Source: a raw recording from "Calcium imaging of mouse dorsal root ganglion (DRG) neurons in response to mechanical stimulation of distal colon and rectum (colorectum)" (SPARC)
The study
The authors image dorsal root ganglia (DRGs) still connected to the mouse colorectum ex vivo, to characterise how colorectal sensory neurons respond to mechanical and chemical stimuli and in which ganglia they lie.

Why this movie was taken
It is one of many recordings across ganglia, animals and stimuli, not chosen for what it shows. It films the L1 DRG of a 17.5-week female, zymosan group. VGLUT2 sensory neurons express GCaMP6f (brighter when calcium rises); widefield. The stimulus, read from the file name, is fluid flow along the colorectal lining (mucosal shear); onset times are not recorded. Only a small share of a ganglion's neurons serve the colon. Top: fluorescence as deposited, reduced in size. Bottom: same field, aligned, each spot's rise over baseline relative to its surroundings (black none, white 4%), lightly smoothed; changes shared by the whole field are hidden, and focus shifts, movement, debris or dust can light it up. 175 frames, 0 to 34.8 s, one in 12 kept, so brief events can be missed. Scale not recorded; the record's pixel size and frame rate do not fit this file.

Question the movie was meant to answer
Do any neurons in this ganglion change their calcium signal during the recording with mucosal shear, and if so which, when and for how long?

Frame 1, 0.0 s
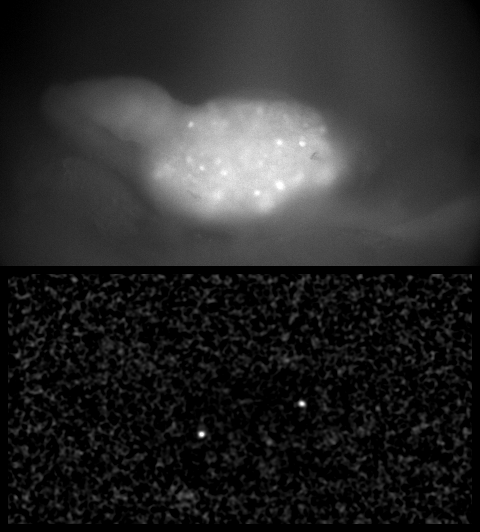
The L1 dorsal root ganglion houses the cell bodies of sensory neurons whose peripheral axons run out to the body, a minority of them to the colorectum, which T13-L1 ganglia share with the lumbosacral ones (PMC6513768), while their central axons enter the spinal cord. The dimmer tapering lobe joined to one end of the bright oval ganglion is probably its nerve or root. When flow shears the mucosa, force on endings in the colon wall should open mechanically gated channels. Spikes that reach the soma would then open voltage-gated calcium channels, and GCaMP6f in the VGLUT2 neurons would brighten within a fraction of a second and fade more slowly as calcium is cleared. Intracolonic zymosan makes mice hypersensitive to colorectal distension in other work (PMC3477568), so it may lower their threshold.

Most of the ganglion is quiet relative to its own baseline, its diffuse glow coming from many out-of-focus neurons. About half a dozen somata stand out, but resting brightness can reflect GCaMP level or a chronically high calcium load as well as firing. Two neurons sit clearly above baseline, a small soma mid-ganglion toward the lobe and another near the opposite end, pressed against one of the steadily bright somata rather than being that soma, so their calcium is already raised as filming starts. With the shear onset unknown, this could be ongoing spontaneous firing, an early response or the tail of an earlier one.

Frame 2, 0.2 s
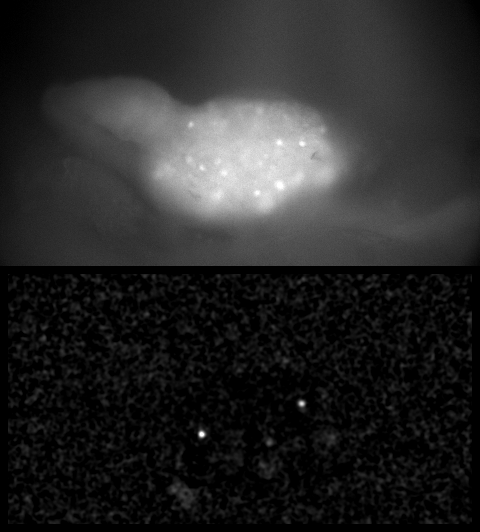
The same two neurons, one in the lobe-side half of the ganglion and one near the opposite end, still hold raised calcium, with neither clearly climbing nor fading over 0.2 s. Continued spiking could hold the level by letting calcium in about as fast as pumps and mitochondria remove it. Slow clearance after an earlier burst would look much the same over so short a time, because GCaMP6f in DRG somata of this kind of preparation takes one to two seconds to return to baseline after a spike (PMC6513768). The interval therefore does not separate ongoing firing from a decaying tail, nor does it tie either cell to shear.

The other bright somata stay near their own baselines, so no further neuron is clearly recruited. A small faint spot in mid-ganglion, hinted at before, and some broader haze near the ganglion's edges are too weak to call responses; the haze could be out-of-focus cells or a slight tissue shift.

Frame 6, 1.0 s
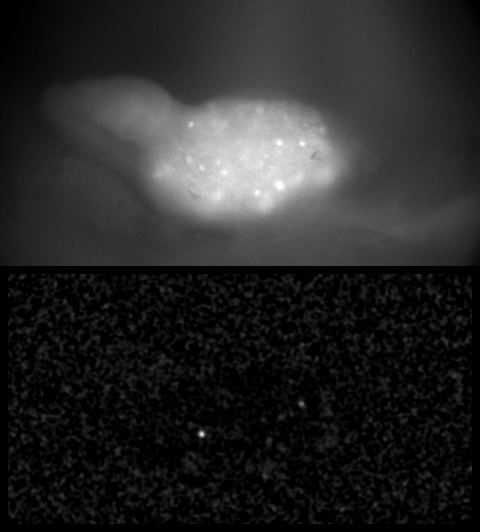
Calcium is now falling in both active neurons, which favours the tail of an earlier burst over steady firing. The neuron near the far end of the ganglion drops frame by frame to well under half its earlier rise, while the lobe-side neuron dims more slowly and stays clearly above baseline. A smooth decline with no rebound suggests that spiking has stopped or slowed, so that plasma-membrane and ER pumps and mitochondria now remove calcium faster than voltage-gated channels admit it. The slower fade could reflect a larger load, weaker clearance or a few continuing spikes. The lobe-side signal also began near the top of the display range, which can mask early loss.

The faint mid-ganglion spot sinks into the background too, so it may have been a third, weaker transient, though a slight focus drift could do the same. No other neuron is recruited. Whatever drove these cells happened before filming began, so shear cannot be credited or excluded.

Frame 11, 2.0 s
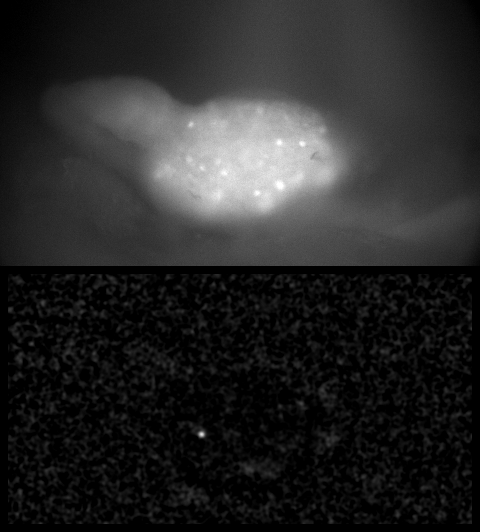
The two neurons now part ways. The far-end cell has cleared most of its calcium, its GCaMP signal sinking from about 5% above rest at the start to about 1% by 2.0 s. It halves in about 0.8 s with no rebound, close to the one to two seconds that DRG somata take to recover after a spike in this kind of preparation (PMC6513768). It has therefore probably had little or no further spiking since filming began, and its pumps have only a small remainder to remove.

The lobe-side neuron barely changes over the same second and stays well above its baseline. A load simply draining should have faded as the far-end cell's did, so a decaying tail is less certain for this cell than the last note implied. A few continuing spikes are probably topping up its calcium, although mitochondria releasing what they took up could also slow the fall.

No new soma clearly joins them. A patch that flares briefly below the lobe-side neuron lies over a dark fibre of debris and is broader than a cell, so it is probably movement; a broad, weak rise along the lower edge also lacks a sharp soma shape. Nothing yet marks a shear onset.

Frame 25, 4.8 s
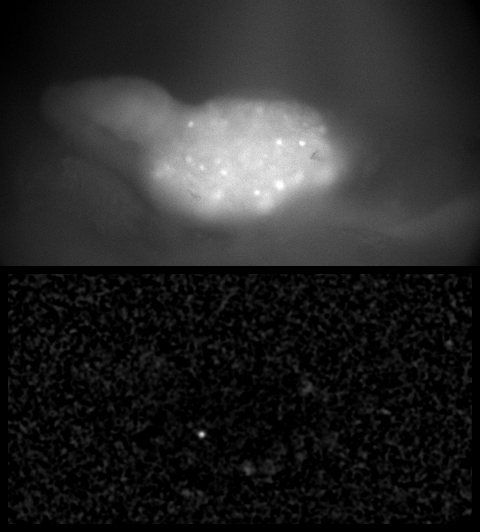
The lobe-side neuron is probably still firing. Its GCaMP signal rises modestly from 2.4 s to a high around 3.4–3.8 s, then eases back to about its 2.0 s level or slightly below by 4.8 s. Pumps clearing a single earlier load would give only a decline, so this slow swell favours fresh calcium entry, most likely a few more spikes opening voltage-gated channels in the soma, with clearance then catching up. Calcium release from internal stores could also contribute. A focus change explains it less well, because small steady somata on either side of the cell do not swell with it. This weakens the earlier reading of the cell as a simple decaying tail.

The far-end neuron loses the last of its rise by about 4.5 s, so its transient has ended. No other soma is clearly recruited. A broad patch near the ganglion's lower edge has strengthened since about 1 s and now holds; it is wider than a sharp soma, so it could be an out-of-focus neuron or a slow focus drift. A renewed rise in one cell, with no known shear onset, fits spontaneous activity as well as a response.

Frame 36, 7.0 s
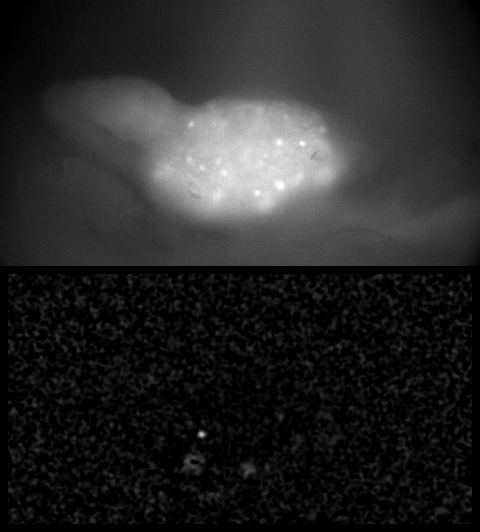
The lobe-side neuron goes through a second calcium swell, which strengthens the case that it is firing intermittently. Its GCaMP signal climbs from 4.8 s to a high around 6.0–6.2 s, then falls by 7.0 s to about where it began. The likeliest cause is another few spikes admitting calcium through voltage-gated channels, followed by a pause in which pumps catch up. Calcium never returns to baseline between the swells, so each new load probably arrives before the last is cleared. Two swells about 2.5 s apart are too few to call a rhythm.

A third neuron probably joins. A compact, soma-sized rise of about 2% peaks around 6.0–6.4 s close beside a bright soma in the far-end half of the ganglion. That bright soma does not shift, so movement explains the rise poorly, and a few spikes in a dim neighbour are likelier.

Signal also appears around the dark debris below the lobe-side cell at 6.6–7.0 s and follows its outline, so it is movement rather than firing. A broad patch near the ganglion's lower edge persists without a sharp soma outline; an out-of-focus neuron remains possible. The far-end cell stays quiet, and shear remains unproven as the driver.

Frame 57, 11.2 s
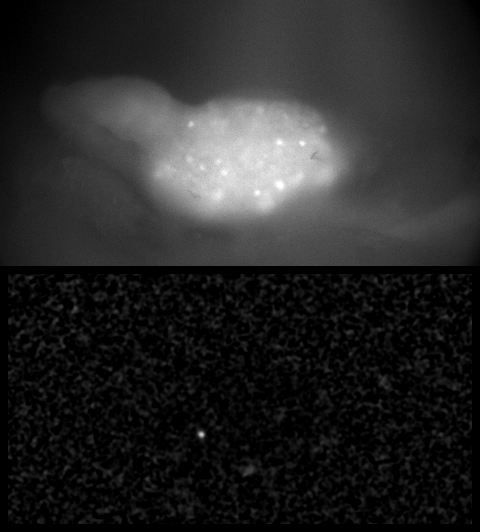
The lobe-side neuron takes in calcium a third time, so the case for intermittent firing grows. Its GCaMP signal falls to a low near 7.8 s, climbs with a brief check at 9.0 s to a high around 9.8 s, then drops by 10.4 s and holds well above baseline to 11.2 s. The rise takes about two seconds and is probably the sum of several spikes rather than one, with pumps gaining again once firing slows. The highs now fall about 2.5 and then 3.7 s apart, which suggests irregular activity rather than a pacemaker rhythm.

The probable third neuron, beside the bright soma in the far-end half, loads again to about 2% from 8.6 to 10.4 s. Both its rises overlap swells of the lobe-side cell, which could reflect a shared drive or chance; its unmoving neighbour and the steady somata near the lobe-side cell argue against tissue movement.

The lower-edge patch holds at a little over 1% while the debris signal comes and goes, and is about twice a soma's width. At another focal depth of this ganglion, in a second shear recording, a sharp soma at the same place loads strongly, so an out-of-focus neuron is now the likelier source. The far-end cell is quiet and nothing marks a shear onset.

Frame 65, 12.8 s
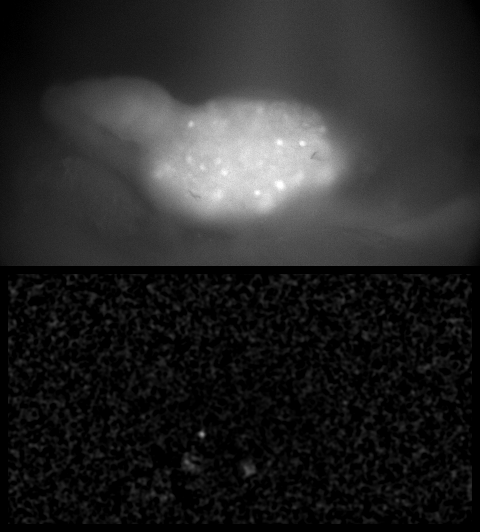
The lobe-side neuron now seems to pause long enough for clearance to get ahead. Its GCaMP signal rises slightly to a smaller high around 11.6 s, then falls through 12.2 and 12.6 s to a clearly lower level at 12.8 s, still above baseline. The small crest suggests a few more spikes briefly outpaced the pumps and mitochondria. The fall that follows suggests that spiking stopped or slowed, so less calcium entered through voltage-gated channels.

Signal returns around the dark debris below the cell only at 12.8 s, and the neuron was already dimming before then, so movement is a weak explanation for its fall.

The lower-edge patch keeps about the same strength throughout, with or without the debris signal, as a neuron loaded below the focal plane would. The spot beside the far-half bright soma has weakened to about 1%. The far-end cell stays quiet, and no new soma is clearly recruited.

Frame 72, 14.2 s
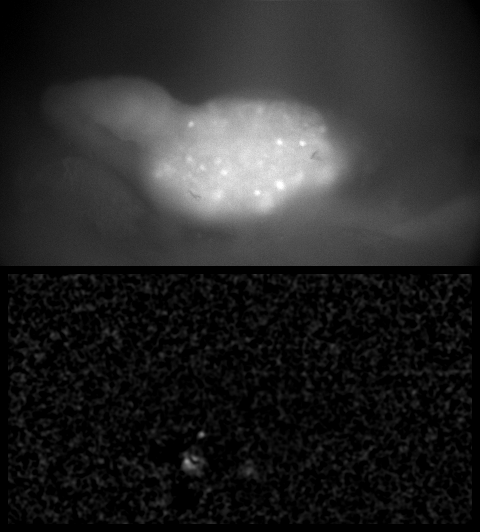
The lobe-side neuron stops losing calcium for a moment, then resumes clearing it. Its GCaMP signal stays roughly level from 12.8 to 13.6 s, then dims through 13.8 and 14.0 s to its weakest here at 14.2 s, still above baseline. A brief balance of entry and removal, perhaps from a few spikes, followed by sparser firing would fit. There is no clear new swell, so the pause suggested at 12.8 s mostly holds.

The strong signal just below the cell is probably not a recruited neuron. It vanishes by 13.2 s and returns at 14.0–14.2 s, tracing the dark debris and flanked by signal loss, as displaced tissue would. The same shift may deepen the neuron's last dimming, although the fall begins before it.

The lower-edge patch wavers at much the same strength whether the debris signal is present or absent, which supports an out-of-focus neuron over movement. The far-end cell shows no clear renewed rise, and nothing marks shear onset.

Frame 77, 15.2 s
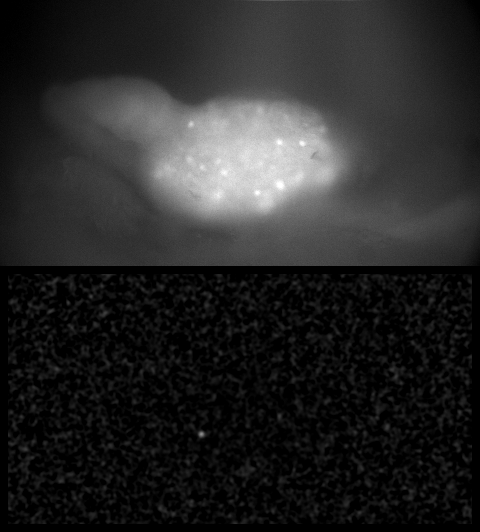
The lobe-side neuron stops clearing calcium and may be starting to load again. Its GCaMP signal dips slightly to a low near 14.6 s, then recovers through 14.8 and 15.0 s to a modestly higher level at 15.2 s. A few fresh spikes opening voltage-gated channels would do this. The rise is only about 1% and coincides with the tissue settling: the signal around the debris below the cell fades from 14.4 s and is gone by 15.2 s, while the debris itself blurs. Steady somata on either side of the neuron do not share its swells, however, so movement is the weaker explanation.

The lower-edge patch weakens over the same second, as an out-of-focus neuron clearing its calcium would. The far-end cell remains near baseline and no other soma is clearly recruited, so shear onset stays unmarked.

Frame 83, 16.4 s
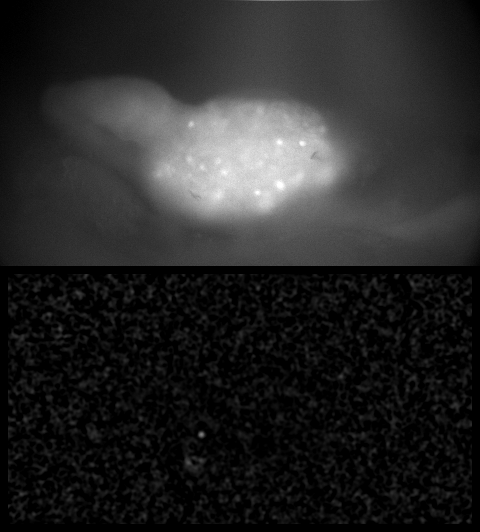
The lobe-side neuron keeps its calcium load roughly steady, with entry and removal close to balance. The small rise I noted at 15.2 s does not build into a swell. The GCaMP signal holds to 15.4 s, slips slightly at 15.6–15.8 s, then recovers by 16.2–16.4 s to about the 15.2 s level or a little above. Pumps working alone should have carried the cell further toward baseline, so a few sparse spikes are probably still topping it up, although slow release from mitochondria could also hold the level.

The signal around the debris below the cell flickers at 15.6 s and returns from 16.0 to 16.4 s, so the tissue is shifting again. This time the neuron recovers as that signal grows, whereas earlier the two moved oppositely. Movement therefore has no fixed effect on its reading, and changes this small cannot be assigned to firing.

The lower-edge patch shows faintly to 16.0 s, then fades, still without a soma outline. The far-end cell stays quiet and no other neuron is clearly recruited.

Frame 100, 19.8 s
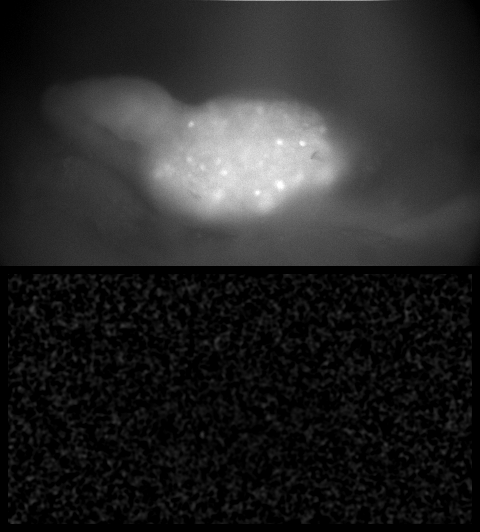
The lobe-side neuron clears much of its calcium but does not quite reach baseline. Its GCaMP signal rises to a small high at 17.0 s, drops by 17.6–18.0 s, recovers partly at 18.6 s, then falls through 19.2 s to about 2% above rest at 19.8 s, roughly a quarter of its opening level. The two brief rises, each smaller than the earlier swells, probably reflect a few spikes, after which firing became too sparse to offset pumping. The cell sheds about half its remaining load within 1.2 s, about the pace at which DRG somata recover after a spike in this kind of preparation (1–2 s, PMC6513768). Slow mitochondrial release therefore looks a weaker explanation for its long elevation than repeated calcium entry.

The debris signal fades by 18.6 s and the debris blurs by 19.8 s, but the small somata beside the neuron keep their contrast, so the loss is clearance rather than defocus. The lower-edge patch and the spot beside the far-half bright soma have also sunk to background or nearly so. The far-end neuron stays quiet and no other soma is recruited, so no shear response is marked.

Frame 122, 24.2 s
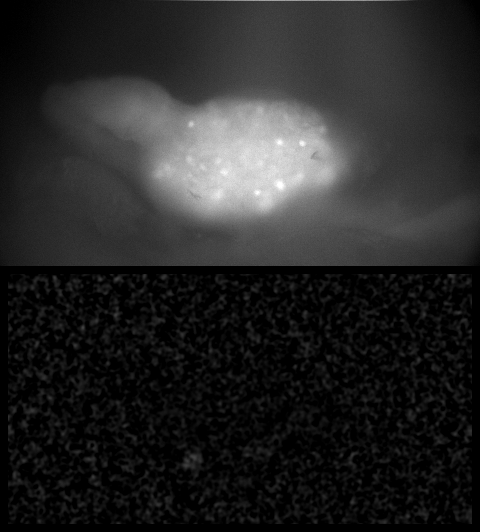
A neuron on the far-end side of mid-ganglion probably fires briefly. Its GCaMP signal, hardly above noise at 19.8 s, climbs to about 2% at 20.6–20.8 s and fades to baseline by about 22.6 s. A few spikes admitting calcium, then pumping over one to two seconds, would fit. The spot is slightly wider than a sharp soma, so the cell probably lies a little out of focus. Debris signal flares at 20.8 s too, but the bright soma beside the spot does not shift, which makes movement less likely. It is not the faint spot of the opening, which lay elsewhere in mid-ganglion.

The lobe-side neuron swells weakly once more, to 2–3% at 20.4–20.6 s, then clears to baseline by about 23 s, so its long activity seems to be ending. The small somata near it keep their contrast, so defocus does not explain the loss. The patches at 22.0, 23.4 and 24.2 s follow the debris and are probably movement. Two small rises together could reflect a shared input such as shear, but chance would do the same.

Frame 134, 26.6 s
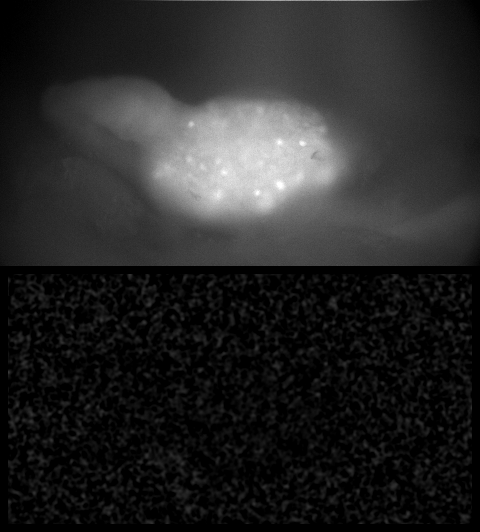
The ganglion is nearly quiet. The lobe-side neuron gives only a last slight rise of about 1%, starting near 25.2 s and fading from about 26 s, possibly a spike or two followed by clearance; steady somata near it do not share the change. The far-end neuron and the cell that probably fired near 20.6 s stay at background, so any spiking there is too sparse to load a soma with detectable calcium. Several somata remain bright in the raw image, and those dim enough to be read show no change, so their brightness reflects GCaMP level or a steady calcium load rather than new activity; the very brightest sit at the top of the recorded range, where a change would be hidden.

The patch over the debris lingers weakly to about 25 s and then goes, which again fits movement. If shear is flowing now, it is not clearly driving these neurons; if it has ended or not begun, this is close to rest.

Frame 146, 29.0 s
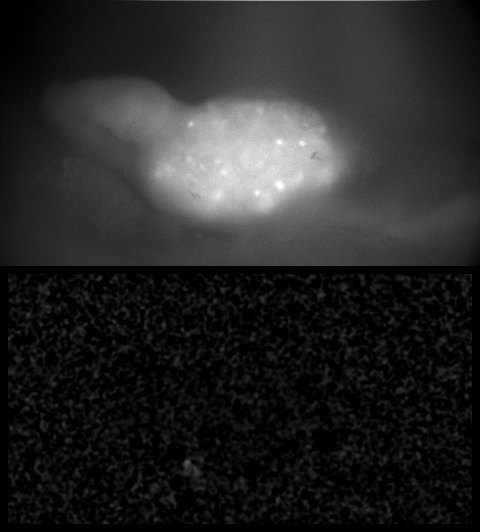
The ganglion comes to rest: no soma shows a lasting calcium rise from 26.6 to 29.0 s. The lobe-side neuron settles at its lowest level so far, and the far-end neuron and the mid-ganglion cell that probably fired near 20.6 s remain at baseline, so voltage-gated entry, if any, is too small or brief for GCaMP6f to report here. The lobe-side cell has wound down in progressively smaller rises rather than switching off at once. Its earlier activity was therefore an episode that ended, not continuous firing.

The weak signal toward the lobe-side edge at 27.4–28.2 s is broad and changes shape between frames, and at 29.0 s it lies over the debris, which looks sharper again. Small movements or focus changes explain this better than a recruited neuron. Faint specks elsewhere at 28.2 s do not persist. Shear could be absent, or flowing without exciting these cells; this silence cannot tell which.

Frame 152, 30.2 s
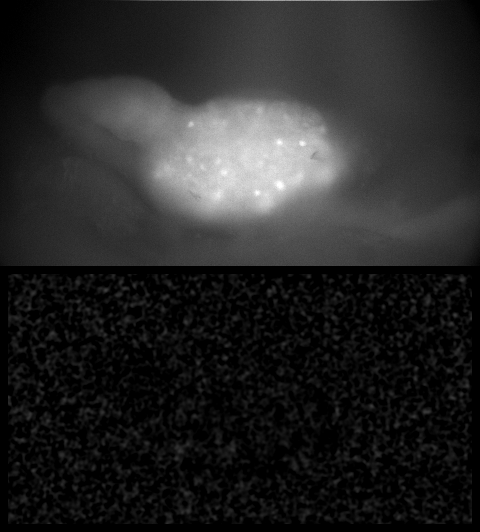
The ganglion remains at rest: no soma gains calcium from 29.0 to 30.2 s. The lobe-side neuron, the far-end neuron and the mid-ganglion cell all stay at baseline, and the lobe-side cell has now gone about four seconds since its last slight rise. Its endings or soma have probably stopped generating enough spikes to load it with calcium, whether because a drive ended, the cell adapted, or a spontaneous bout ran out.

The only signal lies around the debris; it is split by the debris outline, strongest near 29.2 s, and gone by 30.2 s as the debris softens, so it is movement or focus rather than a neuron. The small somata near the lobe-side cell keep their contrast, which makes its silence trustworthy. Nothing here marks shear starting or stopping.

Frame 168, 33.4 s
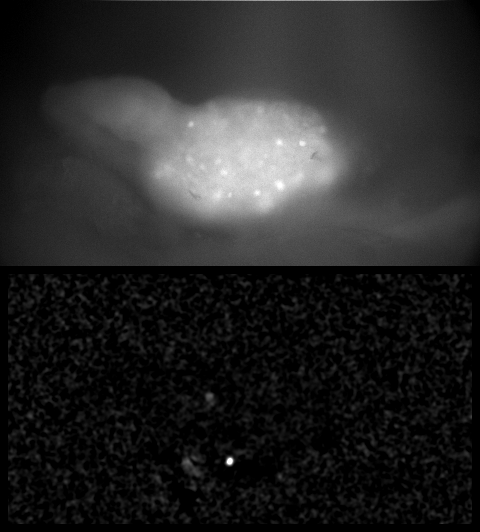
A previously quiet neuron is loading with calcium, the clearest recruitment in this movie. It lies in the lower part of the ganglion, just beside a soma that was already bright, which separates it from the debris. Its GCaMP signal takes a small step to about 1–1.5% at 31.0–31.2 s and holds there for about a second, is distinct by 32.4 s, then climbs steeply through 32.8 s to the top of the display range at 33.4 s, when the soma also stands out in the raw image. A small step and then a steep climb suggest a spike or two followed by a faster train, each spike opening voltage-gated channels before pumps clear the last load. Movement explains this poorly, because the rise is compact and starts before the debris signal returns at 33.4 s.

A weaker, softer spot in the upper lobe-side part builds from about 33.0 s, so it could be a second neuron or the same tissue shift. The earlier active cells stay quiet. The new firing could be a shear response, but spontaneous activity fits too.

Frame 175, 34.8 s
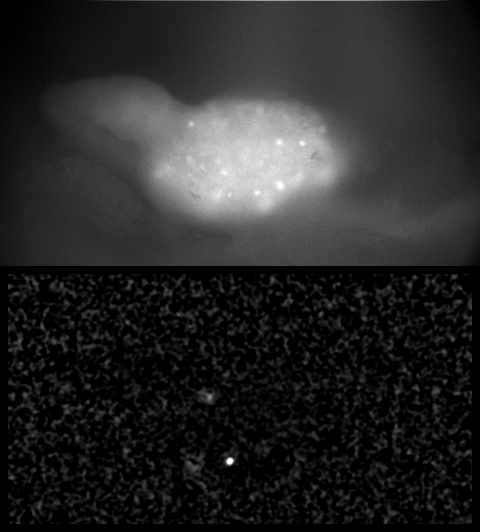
The recruited lower neuron reaches its peak load and then begins to clear it. Its fluorescence tops out about 13% above rest at 33.8–34.2 s and falls to about 10% by 34.8 s, although the normalised view stays at its ceiling throughout. Spiking has therefore probably slowed, letting pumps remove calcium faster than it enters. In this kind of preparation a single spike usually adds a little over 3% and summation begins above about 0.5 Hz (PMC6513768), so the rise probably reflects a train rather than one spike.

The spot in the upper lobe-side part is now more likely a second neuron than the tissue shift I allowed at 33.4 s. It climbs to about 2.5% by 34.4–34.6 s while the debris signal is weaker than at 33.4 s. Its soft halo, without a sharp soma in the raw image, suggests a cell out of focus.

The earlier active cells stay quiet. Two cells loading within about two seconds could share a drive such as shear, but spontaneous firing fits too. The lower cell's strong response lasts at least 2.4 s, its end unrecorded.

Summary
The L1 ganglion houses sensory cell bodies whose spikes, arising at peripheral endings or in the soma itself, open voltage-gated calcium channels. GCaMP6f in VGLUT2 neurons then brightens until pumps and mitochondria clear the calcium. At 0.0 s two neurons were already loaded. The far-end cell cleared smoothly, from about 5% to 1% by 2.0 s and to baseline by about 4.5 s. The lobe-side cell stayed raised far longer, with swells peaking near 3.4–3.8, 6.0–6.2 and 9.8 s and smaller ones to 20.4–20.6 s, probably from intermittent firing; it reached baseline by about 23 s, apart from a slight rise at 25.2–26 s. A cell beside a bright soma in the far-end half probably loaded near 6.2 s and at 8.6–10.4 s, a lower-edge neuron out of focus was probably raised from about 1 to 16 s, and a mid-ganglion neuron probably fired at 20.6–20.8 s. No soma held a clear rise from 26.6 to 30.2 s. A previously quiet lower neuron stepped up at about 31 s, climbed steeply from 32.4 s to about 13% at 33.8–34.2 s, and had begun to clear by 34.8 s. A softer signal in the upper lobe-side part from about 33.0 s is probably another, out-of-focus neuron. Most of the ganglion never changed detectably.

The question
Partly answered. Three neurons clearly change: the far-end cell (0.0 to about 4.5 s, start unseen), the lobe-side cell (0.0 to about 23 s, start unseen) and the lower cell (faintly from 31.0 s, strongly 32.4 to 34.8 s, end unseen). The 0.0, 4.8, 15.2, 26.6 and 34.8 s frames show this sequence. Four more are probable: the cell beside the far-half bright soma, the lower-edge patch (about 1–16 s), the mid-ganglion cell (about 20–22.5 s) and the upper soft spot (33.0–34.8 s). Whether shear drove any of them is not answered: its onset is unknown, two cells were active as filming began, and spontaneous firing fits. Durations are provisional because the recorded frame rate does not fit the file, and sampling may miss brief events.

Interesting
1. The far-end cell and the lower-edge cell are the best candidates for shear. In a second shear recording of this ganglion, at another depth, somata at both places are active in the opening seconds and then clear, whereas both places stay flat in the two distension recordings. Mucosal afferents, which respond to shear but not distension, are known from lumbosacral ganglia (PMC6513768). Confidence is low to moderate: two recordings each, with unknown onsets. Repeated, timed shear with no-flow controls would test it.

2. The lobe-side neuron swells irregularly and winds down, and it also loads, to about 8%, late in a distension recording at the same depth. Its activity is therefore not specific to shear; it may answer both stimuli or fire spontaneously. I am fairly sure of the pattern, unsure of its cause. Long recordings before, during and after each stimulus, with patch recording, would test it.

3. The lower neuron loads while the bright soma beside it stays near baseline, which argues against simple spread between these neighbours; elsewhere, colonic inflammation increases gap-junction coupling among satellite glia (PMC4602093). Confidence is moderate, since the cells may lie at different depths. Confocal imaging and carbenoxolone would test it. Why such somata stay bright is a guess (more GCaMP, a steady calcium load or injury), and the very brightest sit at the recorded ceiling, so their steadiness cannot be judged. A ratiometric indicator and a viability dye would help; colonic retrograde tracing would show which cells serve the gut.

